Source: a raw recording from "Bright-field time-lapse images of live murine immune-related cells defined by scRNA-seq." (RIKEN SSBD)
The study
The depositors filmed single live mouse cells in bright field, then isolated each with an automated cell picker and profiled it by single-cell RNA sequencing, which gave its type. One set covers three cell lines (T cell, leukemia, hematopoietic progenitor); the other covers primary peripheral blood mononuclear cells (CD4+ T, CD8+ T and B cells).

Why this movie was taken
It is one of many single-cell recordings in the blood cell set, collected to pair label-free images with sequenced identity, and was not chosen for any event. It is centred on one primary CD4+ T cell. Greyscale transmitted light, Nikon Ti2-E inverted microscope, 20x objective, one focal plane; there is no fluorescent marker, and brightness is optical contrast that depends on focus. 30 frames, 1 min apart, 0 to 29 min. Field 32 x 32 µm, enlarged 4x (bicubic) to 0.08 µm per pixel from 0.32, so fine detail is limited. Contrast is fixed; no frames were dropped or averaged. The crop appears re-centred on the cell in each frame (inferred), so travel across the dish cannot be read. No treatment or stimulus is recorded; medium, temperature and substrate are unknown.

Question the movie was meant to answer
What do the shape, outline and internal texture of this cell look like in bright field, and how, if at all, do they change over 29 min?

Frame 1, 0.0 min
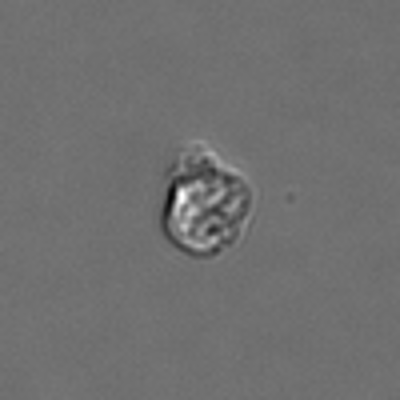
This is a single mouse CD4+ T cell from blood, a helper lymphocyte typed afterwards by its RNA. Resting cells of this kind are known to be mostly nucleus, with condensed chromatin inside a thin rim of cytoplasm holding a few mitochondria, vesicles and the centrosome. Under the membrane lies an actomyosin cortex, tied to it by ezrin-family proteins. Cortical tension keeps a quiet cell round, while local actin assembly or cortical weakening pushes out ruffles, microvilli or blebs, and chemokine or integrin signals can turn these into a polarised crawling shape. With no recorded stimulus, the film asks how stable that surface and interior are over half an hour.

Here the cell is small and compact, about 7 µm across, as expected for an unactivated lymphocyte, but it is not a plain sphere. One pole carries a low-contrast, lobed protrusion reaching roughly 2–3 µm beyond the body, so the cortex is already asymmetric. It could be a ruffling actin-driven front, a cluster of blebs, or a trailing uropod; one frame cannot separate these. The coarse mottling of the body probably mixes chromatin clumps, organelles and surface folds, whose contrast depends on focus. The otherwise continuous, sharp outline suggests an intact membrane, though it does not prove viability.

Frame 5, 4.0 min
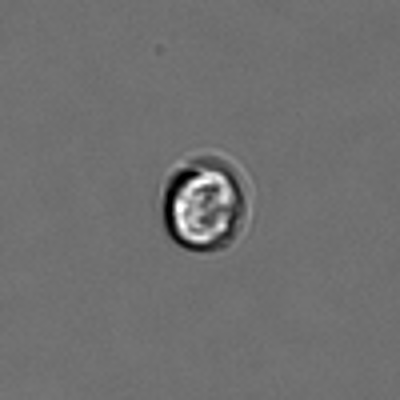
The T cell is actively remodelling its cortex from minute to minute. The polar protrusion regroups as lobes toward one side by 1 min and becomes a single cap on an elongated cell about 9 µm long at 2 min. By 3 min the body is broader, fainter and cleft beneath a curved fold, and it has drawn into a compact oval by 4 min. Myosin contraction against changing actin support could drive this. The speed fits blebbing or ruffling, but one frame per minute cannot follow single protrusions, and rolling would also shift their apparent position.

The cell also travels. A nearby speck, probably stuck to the dish, and the faint fixed background slide past it together, placing the cell about 16 µm from its start after 4 min. For the first 3 min it moves away from its protruding pole, so the protrusion trails, as a uropod would. However, round lymphocytes in sister recordings, including a B cell, travel toward the same side at average speeds of about 3–8 µm/min, so flow or a tilted dish may be carrying this cell passively.

The interior now shows a bright ring around a darker centre, so much of the earlier mottling was probably surface folds or focus rather than fixed chromatin. The outer crescent may be thin cytoplasm or a diffraction halo.

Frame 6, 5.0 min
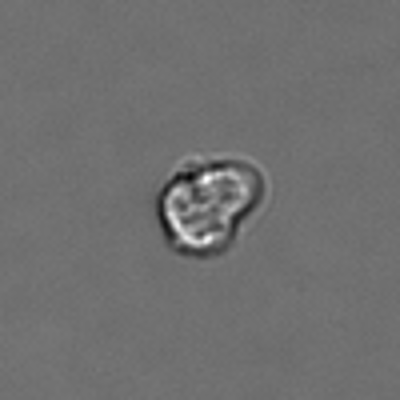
The T cell breaks its compact shape within a minute and pushes out one broad lobe, becoming bean-shaped and about 9 µm long, with a shallow waist on one flank. The lobe rises on the side that carried the thin crescent at 4 min, which makes it more likely that the crescent was partly real cytoplasm and not only a halo. Mottled contents reach well into the lobe, leaving a smooth margin of about 1 µm. A fresh bleb usually starts without organelles, so this looks more like a pseudopod or a squeeze of the whole body, probably by actomyosin contraction at the waist. A bleb already filled, or rolling, remains possible. A small bump near the lobe's base on the other flank suggests a second active patch of cortex.

The inner ring has broken into patches, so it was not a fixed nuclear outline. The nearby speck has left the field, but the fixed background shows that the cell travels about 5 µm in this minute, more away from the lobe than toward it. The lobe is therefore not leading the movement, whether the cell crawls or is carried.

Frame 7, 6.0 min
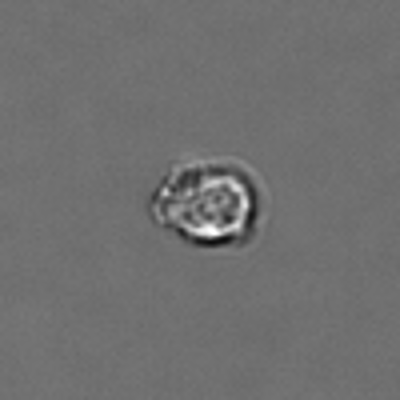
The T cell has lost its broad lobe and waist within a minute and now pairs a smooth, rounded body with a ragged, folded cap at roughly the opposite pole. The cap extends about 2 µm beyond the body, while small beads and dark streaks run back over the shoulder that carried the bump at 5 min, supporting the idea of a second active cortical patch there.

Two sequences fit. The body may have flowed into the lobe, driven by rear contraction, leaving surplus membrane crumpled behind as a uropod-like tail; the notch beside the cap could then be the waist shifted rearward. Or the lobe was pulled back as new actin ruffles or small blebs arose opposite. The cell moves only about 2 µm past the background in this minute, obliquely away from the cap, which weakly favours a trailing tail. Neither sequence can be separated from rolling, but the fine folds make one smooth bleb unlikely.

The bright rim is again nearly continuous around the rounded body, so it probably follows surface curvature and focus more than any organelle.

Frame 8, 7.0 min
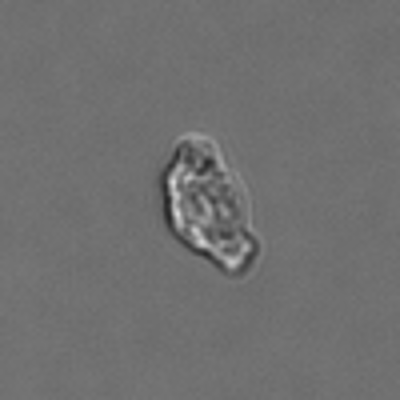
The T cell has stretched into its most elongated shape so far, about 11–12 µm long and 6 µm wide, with protrusions at both ends. One end is a smooth, faint cap over dark mottling; the other is a blunt knob about 3 µm across, set off by a sharp step on one flank. Its outline covers only about a tenth more area than before, so the cell has mainly redistributed its volume, probably with folded membrane supplying the extra surface as cortical contraction squeezed the middle.

This resembles the polarised form of crawling lymphocytes, where an actin-rich front opposes a myosin-rich uropod. The cell has moved about 4 µm past the background, roughly along its new long axis and toward the knob, so the knob leads and the cap trails; if this is polarity, the cap is the better uropod candidate. Two competing protrusions on a passively carried cell would look similar. The long axis has also swung well away from the earlier cap-to-body line, so polarity is either reorienting or the cell has rolled.

The bright inner ring has given way to one bright flank and streaks along the long axis, fitting a less rounded, perhaps flatter cell; a focus shift could contribute.

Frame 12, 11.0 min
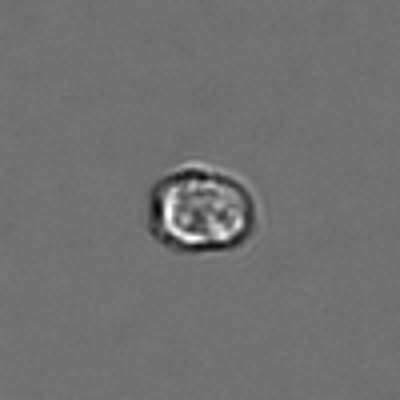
The T cell drops its stretched form within a minute and then cycles again through extension and rounding, so the polarity at 7 min was transient. By 8 min it is nearly round, about 7 µm across, with the knob gone and the end cap reduced to a fold. It becomes two-lobed with a sharp flank notch at 10 min, then contracts by 11 min to an oval of about 8 by 6.5 µm. An established uropod usually persists while a T cell migrates (PMC2808253), so actomyosin tension repeatedly overcoming short-lived protrusions fits better than settled polarity.

A small, faint protrusion recurs on roughly the same side as the 7 min cap, clearest at 9 and 10 min and only a low rise by 11 min. It may mark a persistently weak or actin-active cortical patch, though rolling could mislead. It also lies on the trailing side: the cell keeps moving past the background at about 4 µm/min, whether rounded or extended, so travel does not depend on any one shape. The bright ring returns as the cell rounds, again favouring surface curvature and focus. The smaller outline probably reflects a thicker cell, not lost volume.

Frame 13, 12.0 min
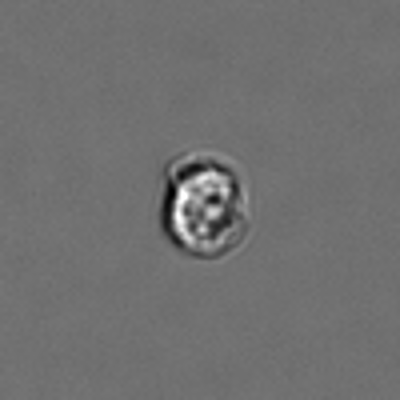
The T cell changes its axis rather than its size: the 11 min oval becomes a similar oval, about 8.5 by 7 µm, with its long axis turned by close to a right angle. Either the cortex relaxed on two sides as it tightened on the others, or the cell rolled. Rolling alone would not easily explain the new surface relief, so some remodelling is likely.

A thin, pale cap now stands about 1 µm off one end, where there was only a low rise at 11 min. It ends in a sharp step on one shoulder, so it is probably real, organelle-poor cytoplasm, either a shallow bleb or a thin ruffle, and not just a halo. A second faint lobe lies along the lower part of the opposite flank, again suggesting several active cortical patches rather than one stable front.

Inside, a compact dark spot sits beside a bright one. This could be a vesicle, a chromatin clump or a surface fold brought into focus.

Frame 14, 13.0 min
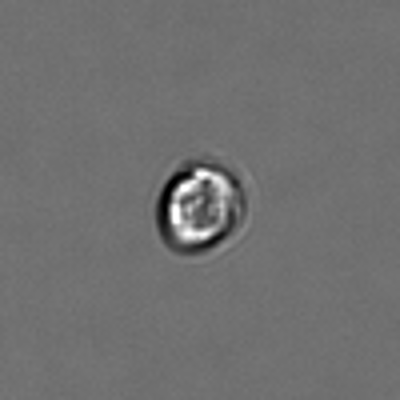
The T cell pulls in its protrusions and rounds up within a minute, shortening from about 8.5 to 7.5 µm while staying about 7 µm wide. The pale cap is gone, leaving only a small step in the rim near that end. The opposite flank lobe is reduced to a thin crescent that now sits higher on that side. Renewed actomyosin tension, with cortex rebuilt under the bulging membrane, probably drew them back. Blebs elsewhere are known to retract over roughly a minute, but collapsing ruffles would look the same here.

If the step and crescent are remnants of the cap and lobe, they have moved around the rim in opposite senses. Simple in-plane rotation would not do that, though tilting could still contribute.

The thick bright ring returns with rounding, as at 4 and 11 min, again suggesting a more curved, perhaps taller cell. The paired dark and bright spots are no longer recognisable, so they were probably a fold or a structure now out of focus.

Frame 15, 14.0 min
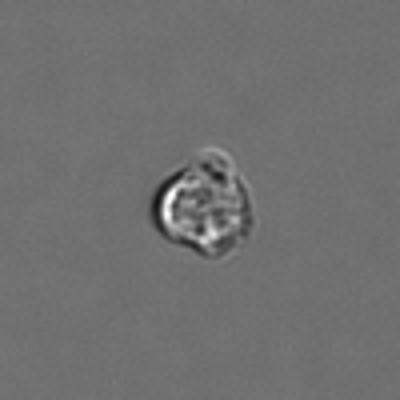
The T cell ends its rounded pause within a minute and pushes out cortex at nearly opposite ends, growing from about 7.5 to 9 µm long. At one end it raises a smooth dome about 3 µm wide and 2 µm high, beside the rim step left where the 12 min cap had been. This supports a locally weak or actin-active patch there, although rolling still limits that match. The dome's even curve and pale margin favour a bleb inflated by contractile pressure. Dark spots at its base could be organelles entering or membrane folded at the neck, and a curled ruffle remains possible.

The opposite end narrows to a blunt, pale-tipped point behind a concave flank, so the cortex is probably yielding or pushing at more than one site, without a clear single front.

The bright ring survives mainly along the smooth flank, while the rest of the body is coarsely mottled. With the larger outline, this suggests a less rounded, perhaps flatter cell, though focus may contribute.

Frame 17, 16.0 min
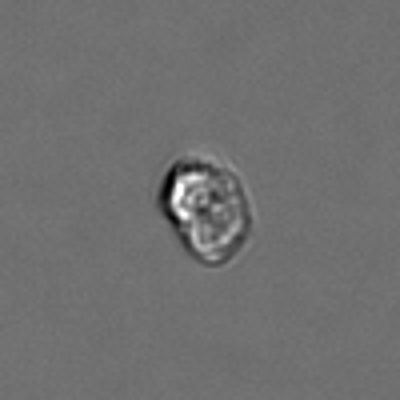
The T cell contracts and then re-extends, probably as cortical actomyosin tension briefly gains on its protrusions and then yields. By 15 min both the dome and the pointed tip are gone, leaving a nearly round body about 7.5 µm across. Such complete loss of the dome within a minute fits a retracting bleb, though a collapsing ruffle or a tilt out of view remains possible.

By 16 min the cell is an oval about 9 by 6.5 µm, tapering into a smooth lobe on the side where the tip stood at 14 min and the rim looked frayed at 15 min. This suggests that cortical patch stayed weak or actin-active through the rounding. Mottled contents fill much of the lobe, and a shallow flank notch marks its base, so body contents were probably squeezed into it, as at 5 min. The former dome site shows only a faint fringe, possibly thin cytoplasm or halo.

Compact shapes at 4, 13 and 15 min hint at repeated contractions, but their uneven spacing and minute sampling cannot establish a rhythm.

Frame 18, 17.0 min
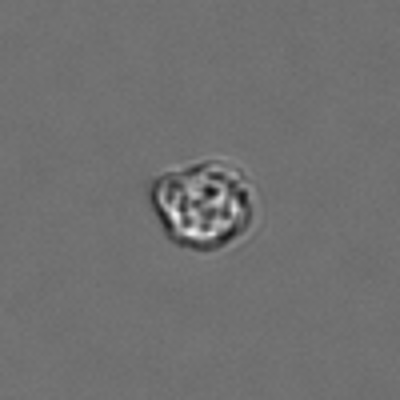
The T cell draws in its long lobe and yields at a different part of its cortex, going from an oval to a broader body about 8 by 7.5 µm. A blunt shoulder now bulges about 1 µm beside a shallow concavity, on the flank that was smooth and strongly edged at 16 min. Contraction around the old lobe could have pushed contents toward a newly weakened patch, since pressure is shared through the cytoplasm. Dark structures extend into the shoulder, favouring a squeeze of body contents over a fresh, clear bleb. However, lobe and notch keep the same order around the rim, so an in-plane turn of roughly 100° with partial retraction would fit too. A faint crescent on the far flank may be thin cytoplasm or halo.

The strong bright edge has faded, and several dark spots, about 0.5–1 µm across, stand out. Mouse lymphocyte nuclei are known to carry compact heterochromatin clumps, which could contribute, but organelles, membrane folds or a focus change remain possible.

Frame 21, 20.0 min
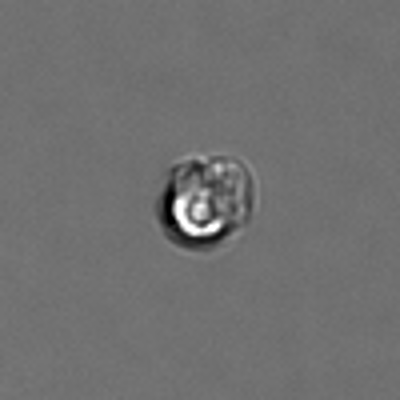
The T cell keeps redistributing its contents between cortical patches, and no lasting front forms. By 18 min it has absorbed the 17 min shoulder into a smooth oval about 9 by 7 µm. By 19 min it swells into a rounded dome with a clear margin about 1 µm deep, above a notch and a crumpled opposite side. Contractile pressure probably drove contents into the dome, leaving surplus membrane folded behind, much as at 6 min.

By 20 min this arrangement has roughly reversed: a smooth, compact body lies where the folds were, with a faint, mottled lobe on the far side behind a cleft. Either the cortex tightened at the former rear as the dome sagged and wrinkled, or the cell tumbled; one-minute gaps cannot separate these.

The intense ring around a bright centre suggests that the compact part bends light like a small lens, being steeper or at another height than the lobe, so it should not be read as a nucleus. The 17 min dark spots did not persist recognisably, which weakens the chromatin reading.

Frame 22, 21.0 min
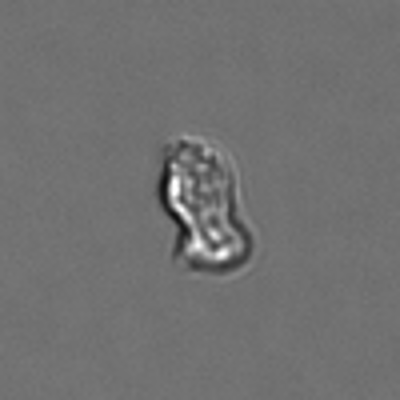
The T cell abruptly abandons its compact form, stretching from about 8 to 11 µm within a minute and narrowing to a waist a little under 5 µm wide. Actomyosin contraction around the middle probably squeezes contents both ways, while weaker or actin-supported cortex yields at the ends. The smooth lobe beyond the waist holds coarse structures with a clear margin, favouring displaced body contents over a fresh, empty bleb. The larger opposite part is mottled, with a beaded tip that could be ruffles, small blebs or gathered membrane.

The length recalls 7 min, but the waist is now much clearer. The stretch coincides with the cell's fastest step so far, about 8 µm past the background in one minute, along its long axis and toward the smooth lobe. The lobe therefore leads and the beaded tip trails, as front and uropod would in a brief crawling polarity. This is not proof of crawling, because round cells in sister recordings are carried toward the same side as fast. A thin spur about 1 µm long beside the lobe may be a retraction fibre, hinting at adhesion, or just a membrane fold edge.

The ring and bright centre have disappeared, supporting their reading as the optics of a steep, rounded body. The outline is about 30% larger, which suggests the cell has flattened.

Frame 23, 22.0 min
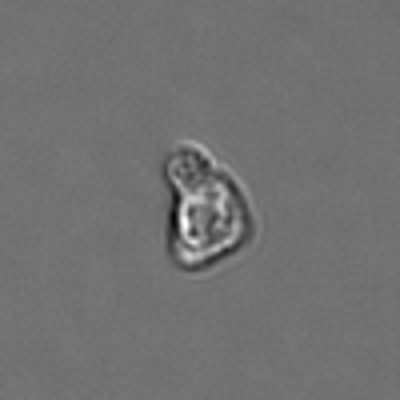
The T cell keeps its long axis for another minute but moves most of its bulk past the waist. The small lobe of 21 min is now the main body, about 7 µm wide, while the formerly larger mottled part is a knob about 3.5 µm across behind a notched neck. Total length falls only slightly, to about 10 µm. Contraction behind the bulk probably drove cytoplasm, and perhaps the nucleus, into the yielding lobe. In crawling lymphocytes a constriction is known to pass rearward along the cell in this way, leaving a uropod. The cell also moves another 5 µm or so past the background, toward the broad end, so that end leads and the knob trails. This is the best hint of directed polarity so far, though passive transport of a cell that retracts one end and swells at the other, or tumbling, remains possible.

The beaded tip has become a smoother cap over dark mottling, fitting gathered membrane and organelles. The spur is gone and a rounded corner fills that flank, so it was probably a fold or short-lived protrusion rather than a lasting retraction fibre.

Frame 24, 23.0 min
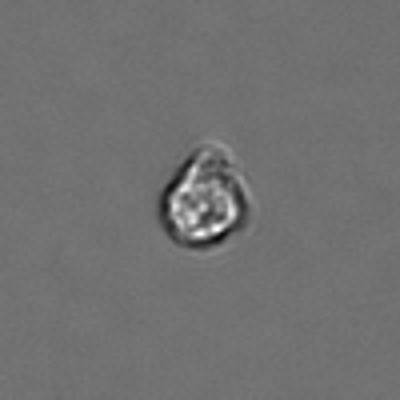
The T cell draws most of its knob into the main body and rounds up, shortening from about 10 to 8.5 µm while staying about 7 µm wide. The neck has filled out, so the formerly concave flank now runs almost straight into a teardrop. At its narrow end remains a pale cap about 2 µm across, with dark spots at its base that may be gathered membrane or organelles.

From 21 to 23 min, bulk crosses the waist and the end left behind then shrinks, which fits the rear being emptied and pulled in by actomyosin contraction. The knob keeping to the same end for three frames supports a brief uropod-like polarity. However, the broad end has also lost its angular corner and shows no new protrusion, so a general cortical contraction explains this step as well, and forward crawling remains unproven.

A strong dark outline with bright patches inside it again suggests a steeper, thicker cell. The interior pattern has rearranged, so individual spots still cannot be assigned to nucleus or organelles.

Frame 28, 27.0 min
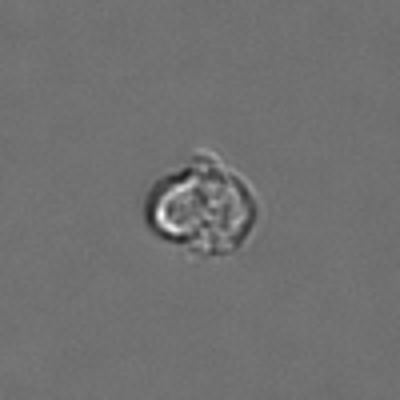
The T cell fails to hold the polarity suggested at 21–23 min and returns to squeezing its contents between cortical patches. By 24 min the shrinking knob has refilled into a mottled lobe about 3–4 µm wide, so that end did not empty steadily. Contraction then absorbs the lobe, leaving a compact oval at 25 min and an angular, strongly ringed body at 26 min, probably steeper or slightly out of focus.

By 27 min the cell yields sideways, widening to about 8.5 µm with a smooth, bright-edged lobe, a mottled half and indentations between them. Actomyosin tension there could be pushing contents both ways, while a ragged fringe beside one indentation may be small blebs or crumpled membrane.

The former knob site carries only a thin pale fringe at 25 and 26 min, then a curved flap about 1.5 µm high at 27 min. The fringe alone is weak evidence, because the illumination brightens the rim on that side in other cells too. A long-lived weak, folded or actin-active patch would explain the flap, but so would a new protrusion at the same place. The site still lies on the trailing side as the cell moves on at about 5 µm/min, which would suit a recurring rear structure.

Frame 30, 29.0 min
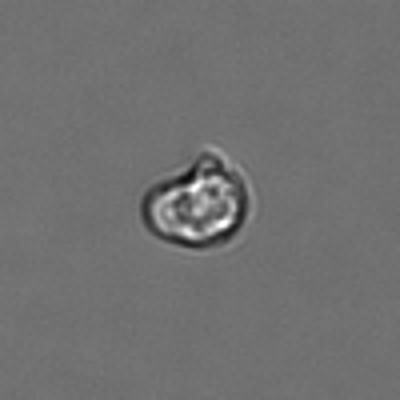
The T cell gathers itself again while its polar flap sharpens into a small knob. By 28 min the two halves have merged into a roughly triangular body, with one straight, bright-edged flank and a clear margin up to about 1 µm deep opposite, perhaps a shallow bleb or thin cytoplasm. By 29 min that margin has narrowed, the ragged fringe is gone and the body is a smooth, strongly ringed bean about 8.5 by 6.5 µm. Cortical contraction probably drew in the loose membrane and thickened the cell.

The knob, about 2 µm wide, now stands beside a concave flank. A protrusion or pale fringe has marked this site since 23 min, favouring a recurring cortical specialisation, perhaps a small uropod, over chance bulges, though a trapped membrane fold fits too. The site trails as the cell moves, which supports the uropod reading.

Over 29 min the cell moves about 130 µm past the fixed background, nearly straight and at about 5 µm/min, while it repeatedly rounds and extends without fragmenting. The shape changes suggest a live, contractile cortex, with early stress blebbing not excluded. The travel does not prove crawling, because round lymphocytes in sister recordings move toward the same side. No interior pattern lasted long enough to identify the nucleus or organelles.

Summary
A CD4+ T cell's shape reflects a balance between cortical actomyosin tension, actin-driven protrusion and cytoplasmic pressure, with membrane folds supplying spare surface. Here that balance probably kept shifting within minutes, as the cell alternated between compact bodies about 7–9 µm across and stretched forms up to 11–12 µm. It began compact with a lobed polar protrusion (0 min), pushed out a broad lobe (5 min) and stretched with protrusions at both ends (7 min). It then rounded and re-extended several times (8–20 min), raising a dome at 14 min that was gone by 15 min. At 21 min it narrowed to a waist, and most of its bulk crossed it by 22 min, resembling brief crawling polarity. The remaining knob shrank at 23 min but refilled at 24 min, so this polarity was not sustained. The cell ended as a strongly ringed bean with a small knob (29 min). Throughout, it moved past the fixed background at about 5 µm/min, nearly straight, for about 130 µm. Round lymphocytes in sister recordings move toward the same side, so passive transport probably contributes. Molecular causes are inferred; rolling and focus change may contribute.

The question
The movie answers this partly. It clearly shows that the outline is continuous but unstable: compact and capped at 0 min, spindle-like at 7 min, domed at 14 min, waisted at 21 min and bean-shaped at 29 min. Shape often changed between consecutive frames, so protrusions that came and went within a minute were missed. Texture also changed, from coarse mottling in extended forms to a bright inner ring in many compact ones, but this mixes surface curvature, thickness, focus and contents. The nucleus and organelles could not be identified. Travel can be recovered from the background despite the re-centred crop, but crawling cannot be told from being carried, and adhesion and volume cannot be judged from one plane. One cell cannot define the CD4+ type.

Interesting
First, protrusions recur toward roughly the same side at 0, 7, 14, 21 and 29 min, despite intervening losses, and that side trails as the cell moves. This could mark a recurring rear specialisation, such as a small uropod. Confidence is low to moderate, because rolling could mislead and the illumination brightens the rim on that side in other cells too. Live F-actin and myosin reporters, with fixed-cell ezrin staining, could test it.

Second, bulk crosses a waist at 21–22 min, suggesting contraction squeezing the cell's contents, perhaps including the nucleus. The stretch coincides with the fastest step, about 8 µm in one minute along the long axis, with the smooth lobe leading. I am moderately sure of the shape change but not of its cause, and one coincidence does not link it to propulsion. A nuclear dye with volumetric imaging every few seconds, with and without myosin or ROCK inhibition, would test it.

Third, the cell remodels and travels without a recorded stimulus. The remodelling could be spontaneous motility, surface contact, activation or handling stress; the travel could be crawling, flow or a tilted dish. Confidence in any one is low. Tracks of inert beads and dead cells in the same dish, viability and annexin V dyes, and comparison of inert with ICAM-1 surfaces could separate them.

